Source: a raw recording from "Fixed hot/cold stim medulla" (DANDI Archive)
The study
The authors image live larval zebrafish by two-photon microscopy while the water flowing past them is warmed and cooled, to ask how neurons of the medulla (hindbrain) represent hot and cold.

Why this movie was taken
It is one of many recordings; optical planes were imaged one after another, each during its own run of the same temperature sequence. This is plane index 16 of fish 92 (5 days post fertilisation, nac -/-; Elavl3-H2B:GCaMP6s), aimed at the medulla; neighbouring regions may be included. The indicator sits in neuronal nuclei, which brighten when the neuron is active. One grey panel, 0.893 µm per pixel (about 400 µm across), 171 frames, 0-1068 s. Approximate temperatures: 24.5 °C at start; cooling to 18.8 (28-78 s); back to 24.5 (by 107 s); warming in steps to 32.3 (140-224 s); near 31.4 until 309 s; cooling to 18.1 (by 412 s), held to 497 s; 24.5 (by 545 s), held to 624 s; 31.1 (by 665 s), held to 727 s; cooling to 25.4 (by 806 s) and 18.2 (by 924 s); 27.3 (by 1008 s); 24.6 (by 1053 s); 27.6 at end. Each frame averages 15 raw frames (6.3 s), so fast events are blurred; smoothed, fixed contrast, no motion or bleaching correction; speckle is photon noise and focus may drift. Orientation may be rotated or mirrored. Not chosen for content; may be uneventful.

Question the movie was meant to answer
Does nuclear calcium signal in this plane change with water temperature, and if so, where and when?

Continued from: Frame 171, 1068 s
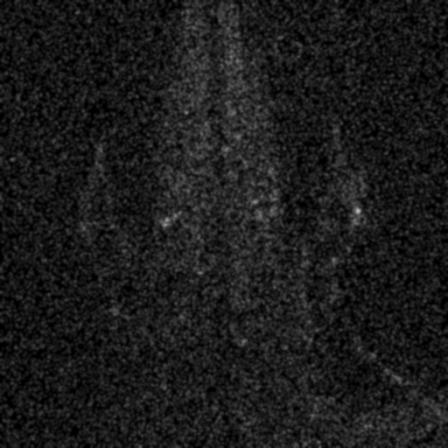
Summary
Sensory neurons carry temperature input to the hindbrain, and H2B-GCaMP6s reports the resulting activity as slow nuclear calcium, averaged over seconds. At 24.5 °C most neurons in both columns were dim (0 s). The first cooling recruited them broadly and on both sides from 50 s, peaking around 75 s, and they were quiet again by 101-151 s. Warming brought no comparable response: a one-frame burst at 214 s, and a sparse row at the broad end that appeared late in both warm periods (from about 232 and 716-729 s).

In the second cooling a few narrow-end cells brightened from about 327 s, well above baseline temperature, before broad recruitment at 383-421 s. Activity narrowed during the cold hold (433-490 s), and most of the rest faded on rewarming by 521 s. In the third, some cells brightened by 798 s and fell quiet at 823 s when cooling nearly stopped. Broad recruitment followed at 898-930 s, a decline within the steady cold hold (936-974 s), and an abrupt loss at 980 s as rewarming began. The plane was quiet and diffuse at the end (1068 s). Cold drive with adaptation fits this sequence. Brief movement may have contributed, and tissue shifts accompanied several jumps.

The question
Yes, for cold. Nuclear signal rose broadly in all three large coolings, across both columns and most consistently at the broad end. The steep onsets came at about 22, 21 and 21 °C (50, 390 and 898 s), and recruitment was gone by about 21-23 °C on each rewarming (94, 521 and 986-993 s). At a steady 18 °C it declined but did not vanish (433-490 and 936-974 s), so it both follows cold and adapts. No broad warm response appeared (176-195, 660-704 s). Three other planes of this fish and one plane of a second fish also brightened in the three coolings, so the response is not peculiar to this plane.

The rival explanation is real but incomplete. The tissue slides about 5 µm along the body axis in step with temperature, toward the broad end in cold, and depth probably shifts with it. Yet at matched in-plane position the columns were much brighter at 18 °C (446-490 s) than near 24 °C (31-44, 616 s). Lateral tissue and isolated points rose with the columns; they could be neurons too, or show a shared optical or direct temperature effect on the indicator. The movie cannot separate sensory from motor activity, or securely assign individual cells to absolute temperature or its rate of change.

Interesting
1. Two cold signals may coexist. Most cells switched on near 21-22 °C in every large cooling, suggesting an absolute threshold. A smaller group brightened above baseline during steep cooling from warmth (from 327 s; 773-798 s) and stopped when cooling slowed (823 s), suggesting sensitivity to rate or to recent warmth. Yet the small final cooling, at a similar average rate, recruited no broad population. Confidence is moderate for the threshold and low for the second group; vary starting temperature, rate and depth independently, with tail tracking and volumetric imaging.

2. A one-sided curved band beside the midline, sometimes closing into a loop 20-27 µm across, returned at the same site in successive coolings and was still distinct at 980 s. It could be an unusual cell group with cold input, high expression or an obliquely cut boundary. The recurring site is fairly certain, its function is not; image a z-stack with a structural marker and repeat in other fish.

3. A pair at the outer edge of one column stayed bright at baseline through 635 s but faded by 660 s, and a similar site faded during the first warming. Both stayed dim early in the next cooling (339-383 and 791-804 s), when the columns were back near their baseline position. Warmth may suppress tonic neurons for some time afterwards. Confidence is low because depth may lag behind in-plane position; repeat warm steps with a calcium-insensitive nuclear reference.

